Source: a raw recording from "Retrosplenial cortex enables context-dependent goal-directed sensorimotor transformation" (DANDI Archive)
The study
Thirsty head-fixed mice learn to lick for water within 1 s of a 3 ms deflection of one whisker, but only while one of two background noises plays (alternating every 20 trials); licking after a 10 ms tone is always rewarded. The authors ask how context changes the flow of cortical activity from sensation to movement.

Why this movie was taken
It is one of many sessions imaging left dorsal cortex through the cleared skull; the excerpt was not chosen for what it shows. Awake mouse RD039, GCaMP6f in layer 2/3 excitatory neurons (line inferred): brighter means more population calcium, though blood volume also alters brightness. One dF/F panel, -1.9% (black) to +4.5% (white), relative to each pixel's 25th percentile in the clip; no haemodynamic, motion or bleaching correction. Anterior right, lateral up, midline at the bottom; the top right corner is outside the brain. Each frame averages 15 raw frames (about 0.15 s), so fast sequences are blurred; single cells are not resolved. Pink noise (whisker rewarded). Whisker deflections at 2.9, 13.0 and 19.9 s; first licks about 3.3, 13.4 and 20.2 s, each with water. Approximate positions (x from left, y from top, %): whisker S1 (36,42), whisker S2 (34,26), tongue/jaw S1 (61,41), tongue/jaw M1 (74,52), anterolateral motor (80,66), whisker M1/M2 (70,81), retrosplenial (43,90).

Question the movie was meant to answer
Does dorsal cortex brightness change around whisker deflections and licks in this context, and if so where and when?

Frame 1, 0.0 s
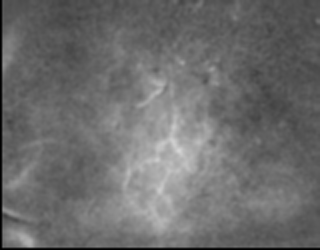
The left dorsal cortex of an awake, thirsty mouse is waiting between trials, 2.9 s before the first whisker deflection. Excitatory neurons in layer 2/3 carry GCaMP6f, which brightens when spiking lets calcium in, so each patch reports a local population rather than single cells. In mice generally, a deflection signal travels through brainstem and thalamus to whisker S1, then reaches S2 and whisker motor cortex within tens of milliseconds. Licking engages tongue/jaw sensory and motor areas and anterolateral motor cortex. Here pink noise signals that whisker touch will pay, and the experiment asks how such context shapes the route from touch to lick.

At this moment whisker S1 and tongue/jaw S1 are diffusely raised, by about 1.2 to 1.5%, with no focal sensory or licking response. Cortex medial to them, probably limb and trunk somatosensory cortex, is raised more, to about 2.4%, perhaps from posture, a starting movement or spontaneous activity. A branching vessel tree stands out brighter than this tissue. Neurons cannot explain that pattern; these vessels, probably arteries, may be narrower now and absorb less light than at their own baseline, so part of the surrounding elevation could also be low blood volume. A faintly bright spot at the posterior-medial edge hints that the brain is also slightly displaced.

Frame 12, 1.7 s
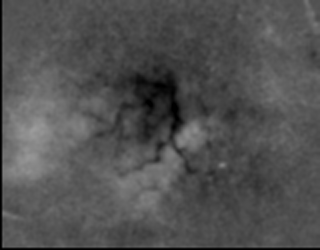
A population of excitatory neurons in limb and trunk somatosensory cortex, medial to the whisker and tongue/jaw areas, fired a strong burst more than a second before any whisker deflection. Calcium rose there within 0.3 s and stayed at or near the top of the display until about 0.75 s. By 0.9 s the activity reached further posteriorly, then faded through 1.4 s, leaving two weak remnants. A bright posterior-medial spot and displaced vessel edges show that the brain shifted from 0.15 to 0.6 s, so a limb or body movement probably drove the burst. The burst outlasts that shift, as calcium should. Posterior cortex, probably visual, is now modestly raised.

Blood flow then followed. The vessel tree that was bright at the start is now dark along its trunk and branches, with a dark zone in the tissue beside whisker S1. Dilating arteries holding more light-absorbing blood would do this, and the delay of about a second suits neurovascular coupling; in other awake mice, arteries of forelimb/hindlimb cortex dilate selectively with locomotion [PMC7556878]. This supports the earlier reading of narrower arteries, and means that dimness near whisker S1 need not be neuronal silence.

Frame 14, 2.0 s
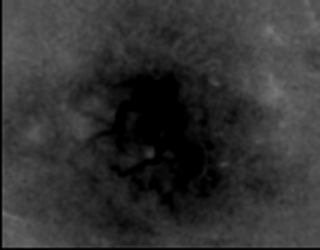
The blood-flow response to the earlier limb and trunk burst is now spreading from the arteries into the tissue they feed. Dimming is strongest along the arterial trunk, then broadens down its medial branches within 0.15 s. By 2.0 s it has merged across the cortex between whisker S1 and tongue/jaw S1 and reached medially into the area that fired. This sequence fits dilation of surface arteries followed by filling of smaller arterioles and capillaries, whose haemoglobin absorbs both excitation and emitted light. The centre is at the display floor, so its true depth is hidden.

The two remnants of limb/trunk activity are largely gone, and the posterior, probably visual, rise has faded. Falling calcium probably contributes, but absorption could mask activity that persists. Only faint elevation remains in lateral frontal cortex. The whisker is still at rest, so its deflection may arrive with blood volume raised beside and partly over whisker S1, where a calcium response could look smaller than it is.

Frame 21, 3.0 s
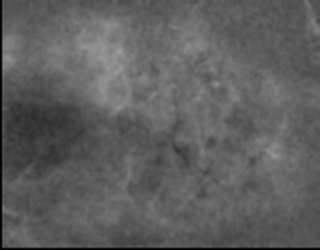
Whisker S1 and S2 respond to the first deflection. Within about 0.1 to 0.25 s of the touch, a focus running from S2 through S1 brightens, S1 climbing from about -0.5 to +1.2% in one step. Most of the cortex was already brightening, and lateral cortex next to S2 had been since about 2.2 s, but S1 gains about 0.7% on its surroundings, the largest such step in S1 so far. The brain has not yet shifted, so touch-evoked calcium is the likeliest cause. In other mice trained on a whisker task, a single deflection likewise evokes two foci, in whisker S1 and S2 [PMC8285666]. No distinct response stands out in whisker motor cortex, and a faint focus near tongue/jaw M1 and anterolateral motor cortex predates the touch.

The wider brightening is largely the blood-volume response reversing. Tissue cleared from about 2.4 s while the arterial trunk and branches stayed dark, and these had nearly faded by 3.0 s. So the touch arrived as absorption over S1 was falling, which adds to the rise there but would not by itself pick out S1 and S2. Posterior, probably visual, cortex dimmed from 2.2 s and still lags, perhaps as blood flow follows its own earlier activity.

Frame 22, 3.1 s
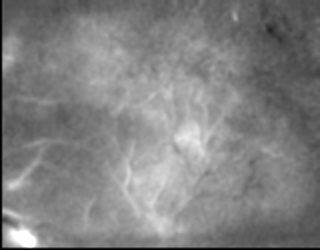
Limb and trunk somatosensory cortex has abruptly become active again, 0.2 s after the touch and about 0.2 s before the first lick, one step behind the whisker areas. A compact focus, probably forelimb cortex, rises from about 0.3 to 3.2% within one frame, and a broader area medial and posterior to it, probably hindlimb and trunk, rises too. The mouse has probably begun a body or limb movement as it prepares to lick, though a wider touch-driven response could contribute.

Whisker S1 and S2 brighten further, S1 to about 2.1%, but no more than the cortex around them, so their local response is not growing. Whisker motor cortex rises modestly, and tongue/jaw and anterolateral areas show no comparable focus.

Vessels also brighten almost at once, far faster than the earlier dilation. Bright-dark pairs at vessel edges, the return of the bright posterior-medial spot and changes outside the brain show that the brain or head shifted, so the weak, widespread rise, including posterior cortex, is uncertain as calcium; the compact limb focus is harder to explain that way.

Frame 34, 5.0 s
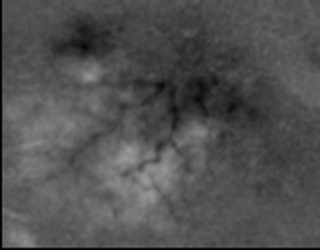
As licking begins, a compact focus rises at the posterior-lateral edge of tongue/jaw S1, at 3.3 s, while whisker S1 falls. This suits tongue or jaw contact and movement taking over from whisker touch, though the brain is displaced at the time. Limb and trunk somatosensory cortex fires more strongly still: about 0.2 s after the first lick, the probable forelimb focus saturates along with hindlimb and trunk areas. Medial frontal cortex rises more weakly. Body movement, licking and water could all drive this, so the frontal rise cannot be assigned to lick command.

The forelimb focus collapses by 3.8 s, but hindlimb/trunk activity outlasts it and fades gradually. That activity remains at about 4.3 s, when displaced vessel edges and the bright posterior-medial spot have almost vanished, so it is probably calcium rather than brain shift. Posterior cortex and the S1/S2 region then stay mildly raised without a sharp whisker response.

By 5.0 s, the arterial tree is dark, about 1.5 s after the peak, supporting the earlier neurovascular delay. Dark tissue near tongue/jaw S1 and lateral to S2, perhaps auditory cortex, probably also reflects added blood, so it need not mean silence.

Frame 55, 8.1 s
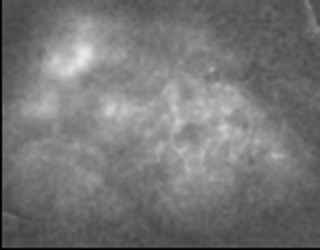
Sensory cortex stays active after the reward, though no new deflection occurs. Limb/trunk cortex rekindles at 5.4 s, then by 6.0 s activity forms a band reaching laterally to whisker S1. At 6.6 s the limb/trunk part is weaker, while foci persist near whisker S1 and posterior-lateral to S2, probably in auditory cortex. Continued body movement and whisking could drive this sequence, but spontaneous activity could too.

The blood response deepens to about 5.5 s and largely clears by 6.6 s. Posterior cortex then dims through 7.5 s, from falling calcium, added blood or both.

By 8.1 s, much of cortex has brightened again, with strong foci in probable auditory cortex and at whisker S1. A sound might contribute to the first, but none is documented here. Whisker S1 can therefore brighten without a deflection, although here it builds over about 0.7 s rather than in the single step seen just after touch. The arterial trunk is now brighter than nearby tissue, suggesting narrowed vessels, so lower blood volume probably adds to the diffuse frontal and tongue/jaw rise.

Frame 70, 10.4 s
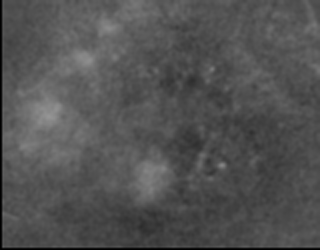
Limb and trunk somatosensory cortex fires twice with no deflection, so the mouse probably moved its limbs or body spontaneously. First, at 8.6 s, probable forelimb cortex beside the medial arterial branches brightens sharply to about 3.6% and subsides by 9.0 s; the brain stays still then, so calcium is likely. At 9.3 s a second, broader rise coincides with displaced vessel edges and the same bright posterior-medial spot seen around the first trial, signs that the brain shifted. The tissue signal outlasts that displacement, narrowing by 9.9 s to a focus in probable hindlimb or trunk cortex that is nearly gone by 10.4 s, so calcium is the likelier source. This recurrence weakens any touch- or lick-specific reading of the limb activity at 3.1 s.

Meanwhile the probable auditory and whisker S1 foci faded by 8.9 s and the arterial tree grew brighter, suggesting that the vessels were still narrow. By 10.4 s that brightness has vanished and tissue near tongue/jaw S1 and along medial cortex is dim, probably as blood volume rises again and calcium falls. Weak patches have newly appeared in probable auditory cortex at 10.2 s and posterior to it at 10.4 s, perhaps in visual cortex.

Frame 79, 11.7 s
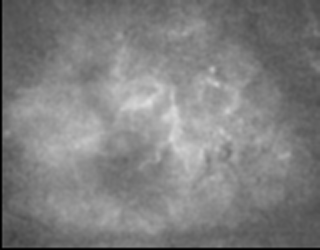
The blood-flow response to the 9.3 s limb/trunk burst peaks and reverses, after which brightness rises across most of dorsal cortex without a deflection. Limb/trunk cortex and the tissue toward tongue/jaw S1 are darkest at 10.8 s, about 1.5 s after the burst began, which again suits neurovascular delay. Posterior-lateral foci, probably auditory and visual, strengthen briefly at 10.5 s. They fade as a dark patch appears just medial to them, perhaps from falling calcium or added blood.

From 11.1 s the tissue clears, and by 11.3 s the arterial trunk stands out bright, suggesting narrowing vessels. Lower absorption probably explains much of the widespread rise, though spontaneous calcium activity may add to it. The patch beside whisker S1, toward tongue/jaw S1, emerges sharply between 11.4 and 11.7 s, so calcium probably contributes there. Hindlimb/trunk cortex lags, perhaps with residual blood or reduced firing. The state resembles 8.1 s, so the deflection at 13.0 s may meet a shifting baseline.

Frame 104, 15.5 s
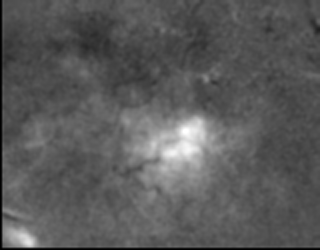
The second trial runs from whisker touch to licking in rapid order. At 13.05 to 13.2 s, just after the deflection, whisker S1 brightens from about 1.2 to 1.8%, gaining on its surroundings, as does a band of cortex posterior to it; S2 follows more weakly. The brain is still steady, so touch-evoked calcium is likely. Limb and trunk cortex rises at 13.2 s as the brain shifts, before the first lick. Then, from 13.35 to 13.5 s, a compact focus appears at the lateral-posterior edge of tongue/jaw S1 as licking begins, while whisker S1 falls sharply. This repeats the order of the first trial. The arterial tree was bright just before touch, suggesting narrow vessels.

Displaced vessel edges and the posterior-medial spot persist through 14.3 s, making the frontal-lateral darkening unreliable. As displacement subsides at 14.8 s, a hindlimb/trunk focus remains, probably calcium from body movement. From 15.15 s the spot returns, and probable forelimb cortex becomes intensely active, about 2 s after the first lick, perhaps from paw movement during licking or drinking. By 15.5 s adjacent arterial branches and lateral cortex are dark, suggesting dilation and added blood, although falling calcium could contribute laterally.

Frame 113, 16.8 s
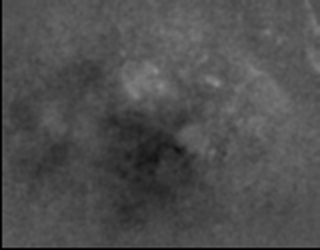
Forelimb cortex ends its burst, and blood volume then rises in the limb/trunk territory next to it. The focus fades from 15.5 to 15.9 s and is nearly gone by 16.2 s, probably as firing stops and GCaMP6f releases calcium. The arterial branches darken steadily to 16.4 s, then the dimming spreads posteriorly through tissue as the branches become less distinct by 16.8 s. This again suits arterial dilation followed by filling of smaller vessels. The darkest area lies medial and posterior to the forelimb focus, so the earlier hindlimb/trunk activity probably helped drive it; falling calcium may add to the dimming.

Activity meanwhile shifts without a deflection: probable auditory cortex brightens at 15.6 s, the whisker S1 border at 15.9 s and probable visual cortex at 16.2 s. By 16.8 s these have faded, and a patch anterolateral to whisker S1, perhaps a face area, rises within 0.3 s, probably from calcium. Continued facial movement or spontaneous activity could explain it.

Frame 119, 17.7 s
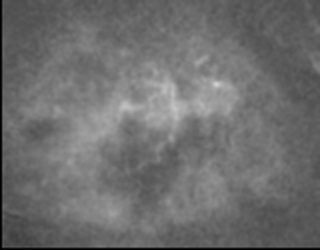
Activity spreads through sensory cortex without a deflection as the limb/trunk blood-flow response reverses. The patch anterolateral to whisker S1 strengthens from 17.2 s and reaches the whisker S1 border by 17.4 s. By 17.7 s its lateral part is fading while a band runs posteriorly and medially, and a separate patch rises at the lateral edge of tongue/jaw S1. The patchy, shifting sequence favours calcium, perhaps with whisking or facial movement, though spontaneous activity could produce it.

Limb/trunk cortex is darkest near 17.0 s and then clears. The arterial trunk is already bright by 17.2 s while the tissue it feeds remains dim, suggesting that arteries narrow before smaller vessels empty. Falling absorption therefore probably adds to the broad rise, but the abrupt brightening near retrosplenial cortex between 17.6 and 17.7 s suggests calcium too. Posterior-lateral cortex, probably visual, dims briefly around 17.4 s, from lower calcium or added blood. As at 8.1 and 11.7 s, whisker S1 brightens without touch.

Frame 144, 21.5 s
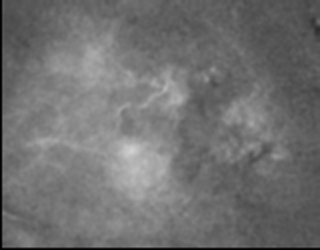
The third trial repeats the order of the first two. At 19.95 to 20.1 s, just after touch, a patch at whisker S1 and its anterior border brightens, with S2, S1 reaching about 1.3%. The step is smaller than in the earlier trials, but it again precedes any brain shift, so touch-evoked calcium is likely. At 20.1 s limb and trunk somatosensory cortex bursts as the brain shifts, before the first lick, and is strongly active at 20.3 s. A separate focus then lights the posterior-lateral edge of tongue/jaw S1 as licking begins and whisker S1 falls, much as at 13.5 s. That repetition strengthens a lick-related reading, though body movement accompanies each.

Displaced vessels and the posterior-medial spot mark brain shift from 20.1 s past 20.9 s, so frontal changes then are unreliable. As the shift subsides by 21.5 s, a hindlimb/trunk focus and a patch near S2 and probable auditory cortex are likelier calcium; the mottled rise near tongue/jaw M1 is less certain.

Before touch, the area beside whisker S1 peaked at 18.3 s amid bright arteries, then faded. Posterior-lateral cortex dimmed by 18.9 s as retrosplenial and nearby cortex stayed raised, perhaps reflecting calcium and blood changes together.

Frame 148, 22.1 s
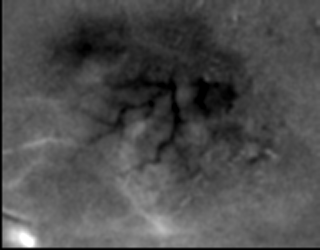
The blood-flow response to the third trial's activity now arrives, about 1.5 to 1.8 s after the limb/trunk burst was seen at 20.3 s, matching the earlier delays. Tongue/jaw S1 and the arterial trunk darken first, at 21.8 to 21.9 s, and the branches follow sharply by 22.1 s, as expected if dilation adds light-absorbing blood. Dark tissue in tongue/jaw S1 and lateral to S2 recalls 5.0 s, so blood supply to areas active during drinking may contribute, although falling calcium could too.

Before this, a patch at the posterior-lateral edge of tongue/jaw S1 brightens to 21.6 s and fades by 21.9 s, probably as calcium from continued licking. The hindlimb/trunk focus becomes diffuse and weakens, while a small patch near S2 survives inside the darkening.

The posterior-medial spot returns at 21.6 s, marking another brain shift, probably with movement. Vessels running toward the midline, probably veins, brighten with it, so displacement may explain them better than narrowing.

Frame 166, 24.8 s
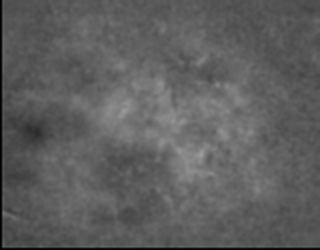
Forelimb cortex fires a brief late burst after the third reward, in the middle of a blood-flow response that is already near its deepest. The focus brightens sharply at 22.5 s, 2.3 s after the first lick, and is gone by 22.8 s. The posterior-medial spot has disappeared by 22.5 s, so calcium explains the focus better than brain shift. A similar burst came about 2 s after the second trial's first lick, so a repeated paw or postural movement during drinking is plausible. A weaker patch between the arterial branches, probably hindlimb/trunk cortex, outlasts it and fades by 23.4 s.

Absorption is strongest from 22.2 to 22.9 s, easing slightly around the burst, when darkness fills the tissue around the arterial trunk and near tongue/jaw S1. The trunk is among the last structures to clear, nearly vanishing by 24.3 s, which weakens my suggestion that arteries recover before smaller vessels. Falling absorption probably supports the broad sensory brightening at 24.8 s, but whisker S1 rises from 23.9 s, perhaps with calcium, again without touch. Posterior cortex dims later, around 24.3 s.

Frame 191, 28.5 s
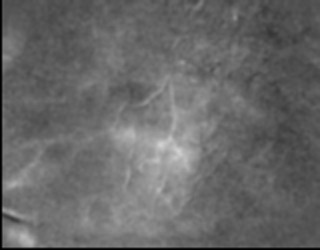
Limb and trunk somatosensory cortex bursts again at 28.5 s with no whisker deflection, much as at 9.3 s, so another spontaneous body movement probably drives it. The posterior-medial spot and displaced vessel edges mark brain shift, making frontal dimming unreliable, but two compact foci within the limb/trunk area, one probably forelimb, are better explained by calcium.

Beforehand, posterior cortex, probably visual, flares to about 2.4% at 25.05 s and is back to baseline within 0.5 s, with the brain still. Calcium is the likeliest cause of so quick and local a swing, probably spontaneous since no event is recorded then. At 25.9 s that cortex is dark while a patch anterolateral to whisker S1, perhaps the face area seen at 16.8 s, brightens briefly. Limb and trunk cortex makes a smaller rise, to about 1.9%, at 26.9 s.

Arterial branches brighten from 25.4 s, suggesting narrowing. At 27.9 s they remain bright while the cortex between them and whisker S1 is dark. Unlike earlier blood responses, this favours reduced firing over added arterial blood, and the quiet tissue then joins the burst within 0.6 s.

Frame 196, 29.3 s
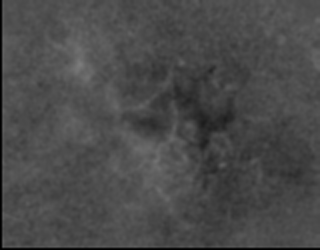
Limb and trunk somatosensory cortex completes a brief burst with no whisker deflection. The probable forelimb focus saturates at 28.7 s, then fades faster than the hindlimb/trunk tissue medial and posterior to it, much as after the first lick, and only a weak remnant persists by 29.1 s. The posterior-medial spot disappears by 28.8 s while the limb signal stays strong, so calcium explains the burst better than brain shift. A brief movement that soon ended would fit this time course. As the burst fades, a small patch near S2 or auditory cortex brightens to 28.9 s and partly persists, probably from spontaneous or movement-related activity.

From 29.1 s, tissue between the forelimb focus and tongue/jaw S1 darkens, and by 29.3 s so does the tissue between the arterial branches. The branches dim but still stand out bright, and this comes only about 0.8 s after the burst was first seen, ahead of the usual arterial darkening. Falling calcium, perhaps with local inhibition, is therefore a likely cause, though early filling of small vessels could contribute.

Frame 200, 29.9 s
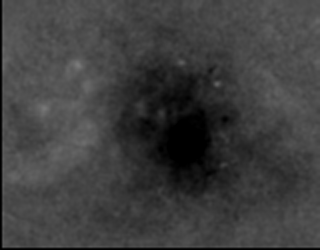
Blood flow probably now answers the spontaneous limb/trunk burst seen at 28.5 s, with the strongest response at or near the probable forelimb focus. Tissue there darkens by 29.4 s, reaches the display floor by 29.6 s, about 1.1 s after the burst, and forms a compact core by 29.7 s that has changed little by 29.9 s. Weaker dimming surrounds it and reaches the edge of whisker S1. The bright arterial branches fade as this happens, consistent with dilation, so I probably favoured falling calcium too strongly at 29.3 s. The core lies in tissue rather than along the arterial tree, suggesting filling of small vessels, although reduced firing after the burst may still deepen it.

Neurons in probable auditory cortex, posterior to S2, brighten sharply at 29.4 s and fade by 29.9 s. A weaker focus and band then rise in posterior, probably visual, cortex. With no deflection and no sign of brain shift, spontaneous or movement-related calcium is likely.

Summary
Dorsal cortex repeatedly cycled between neuronal activity and a delayed blood-flow response. GCaMP6f brightens as excitatory neurons fire, while active tissue also draws in blood that absorbs light. Limb and trunk somatosensory cortex dominated, bursting in all three rewarded trials (from 3.1, 13.2 and 20.1 s) and without deflection near 0.6, 8.6, 9.3 and 28.5 s. Brain shift accompanied most bursts, so body movement is the likely driver, although no behaviour video confirms it. Probable forelimb cortex also fired late, at 15.2–15.5 and 22.5 s, about 2 s after first licks.

Arteries or the tissue they feed usually darkened about 1–2 s after a burst, as at 1.7–2.0, 5.0 and 22.1 s, consistent with neurovascular coupling; a mouse carrying calcium-insensitive GFP also showed a dark arterial tree after licking. As this absorption cleared, sensory cortex brightened broadly at 8.1, 11.7, 17.7 and 24.8 s, probably from lower blood volume plus spontaneous or movement-related calcium. The movie ended with probable forelimb cortex deeply dark (29.6–29.9 s).

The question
Yes, and in a repeated order. First, whisker S1 and S2 brightened within about 0.3 s of each deflection (3.0, 13.05 and 19.95 s), before the brain shifted. The three steps were among the six largest joint S1 and S2 gains in the clip, though the third was small. Two other recordings of this mouse showed an S1 step at the same delay, and the GFP mouse did not. Next, limb/trunk cortex rose, just before the first lick (3.1, 13.2 and 20.1 s). Then, as licking began, the posterior-lateral edge of tongue/jaw S1 rose while whisker S1 fell (3.3, 13.35 and 20.25 s).

Limits remain. Limb bursts without touch, and other whisker S1 rises without touch, mean neither is specific. Brain shift accompanied the limb and tongue/jaw steps, although the 9.3 s shift produced little tongue/jaw rise. Whisker motor cortex showed no distinct touch response, and frontal licking areas remain unresolved. Three rewarded trials, 0.15 s averaging and no contrasting context within the clip cannot establish causal flow or its context dependence.

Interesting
1. Probable forelimb cortex fired about 2 s after the first lick in trials two and three (15.2–15.5, 22.5 s). This could reflect repeated paw or postural movement during drinking. I am fairly sure of the activity, but unsure of its cause. Paw video across many trials, including unrewarded licks, would test it.

2. A compact core near the probable forelimb focus reached the display floor at 29.6–29.9 s without the dark arterial tree seen at 22.1 s. Small vessels may have filled locally, or firing may have fallen after the burst. The darkening is clear; its mechanism is not. Simultaneous haemoglobin reflectance and electrophysiology would separate these.

3. Arteries stood out bright at 8.1, 11.3 and 17.2 s, after blood responses, as whisker cortex brightened without deflection. Vessels may narrow below baseline, adding to spontaneous or whisking-related calcium. Confidence is moderate for narrowing, low for the balance. Vessel-diameter imaging, whisker tracking and calcium-independent fluorescence controls would help.

